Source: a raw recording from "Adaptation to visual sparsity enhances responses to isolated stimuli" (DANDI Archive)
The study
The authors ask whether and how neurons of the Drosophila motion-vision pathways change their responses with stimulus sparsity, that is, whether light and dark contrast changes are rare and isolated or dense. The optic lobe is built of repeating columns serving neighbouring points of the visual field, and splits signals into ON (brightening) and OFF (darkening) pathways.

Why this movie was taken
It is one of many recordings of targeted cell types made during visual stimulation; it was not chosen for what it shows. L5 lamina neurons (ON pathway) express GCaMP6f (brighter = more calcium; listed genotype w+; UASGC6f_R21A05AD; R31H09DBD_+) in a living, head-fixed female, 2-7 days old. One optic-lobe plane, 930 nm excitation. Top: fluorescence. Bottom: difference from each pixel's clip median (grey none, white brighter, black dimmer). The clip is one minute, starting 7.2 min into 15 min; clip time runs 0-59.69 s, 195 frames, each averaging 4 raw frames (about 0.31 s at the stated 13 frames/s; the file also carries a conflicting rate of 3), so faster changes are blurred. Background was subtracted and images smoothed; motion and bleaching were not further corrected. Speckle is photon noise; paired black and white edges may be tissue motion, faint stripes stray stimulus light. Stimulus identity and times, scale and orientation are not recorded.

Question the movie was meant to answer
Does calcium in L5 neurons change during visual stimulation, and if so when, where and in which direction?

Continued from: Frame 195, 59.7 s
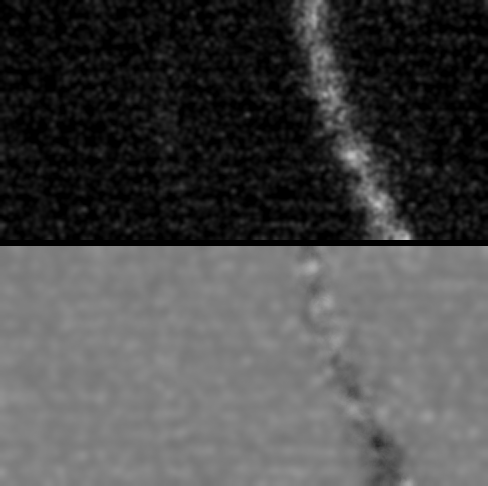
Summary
L5 has one neuron per column. The band is probably one medulla layer of neighbouring L5 arbors. In other work, brightening hyperpolarizes L1 [PMC8967382], reducing its glutamate release; that is thought to relieve inhibition of L5, whose calcium GCaMP6f reports.

Until 24.3 s L5 was low, with pulses of about a second or less. Some involved the whole layer, clearest at 10.2, 13.8 and 20.0-20.9 s; others mainly the columns near the band's end, as at 7.7, 12.6, 15.1, 16.9-17.2 and 22.5 s. Between 24.3 and 25.5 s the whole layer stepped up more than twofold. It then stayed at about twice the early average until 54.5 s, apart from dips near 29.5, 33.5 and 53.5 s and ripples of up to about a fifth. It fell to its early low at 56.0-56.9 s, rose abruptly at 57.2 s and further at 58.5 s, and dropped again at 59.7 s.

The brain moved repeatedly, so many paired bright and dark spots, including those at 39.1 s, are displaced arbors. Signal summed across the band is free of sideways displacement, and these changes remain.

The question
The movie answers this largely for calcium and not at all for visual responses. L5 fluorescence changes in both directions, mostly across the whole layer. The strongest evidence is the step at 24.3-25.5 s and its reversal at 54.5-56.0 s. Arbor pattern and band width are nearly the same in the low and raised states, and frames matched for position still differ about 1.8-fold, so displacement is excluded and defocus is unlikely. The end columns change less than the others, which argues against a simple change in excitation power. Another fly's L5 recording shows the same behaviour, brief pulses and then a sustained step to about 1.8 times. Ripples within the raised state, such as 48.3-48.6 s (about an eighth), are weaker evidence. Without stimulus times, no change can be tied to brightening or darkening, and sparsity cannot be assessed.

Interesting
1. A very faint strip runs alongside the main layer, and its signal follows that layer closely (correlation 0.89; 0.66 for fast changes, against 0.16 for the tissue between). It roughly doubles in the raised state. Two other L5 recordings show such a strip, one with thin processes crossing toward the main layer. It is probably the other L5 medulla layer. Confidence is moderate to high. Single-cell L5 labelling would confirm it.

2. The sustained step could reflect a change of stimulus, such as brighter or denser contrast, or of the fly's state; octopamine is known to modulate visual interneurons with state [PMC7485980]. Confidence is fairly high that calcium rose, low for the cause. Co-expressing tdTomato while tracking movement and stimulus luminance would separate these.

3. Before the step, the end columns pulsed relative to the rest about every 2.5 s. Local repeated contrast could do this. The brain's lengthwise movement has a similar rhythm, preceding these pulses by about 0.6 s, but equally rhythmic movement in the raised state brought much smaller differences between columns. Confidence is moderate for the rhythm, low for a visual cause. Mapping receptive fields during volumetric imaging would test it.

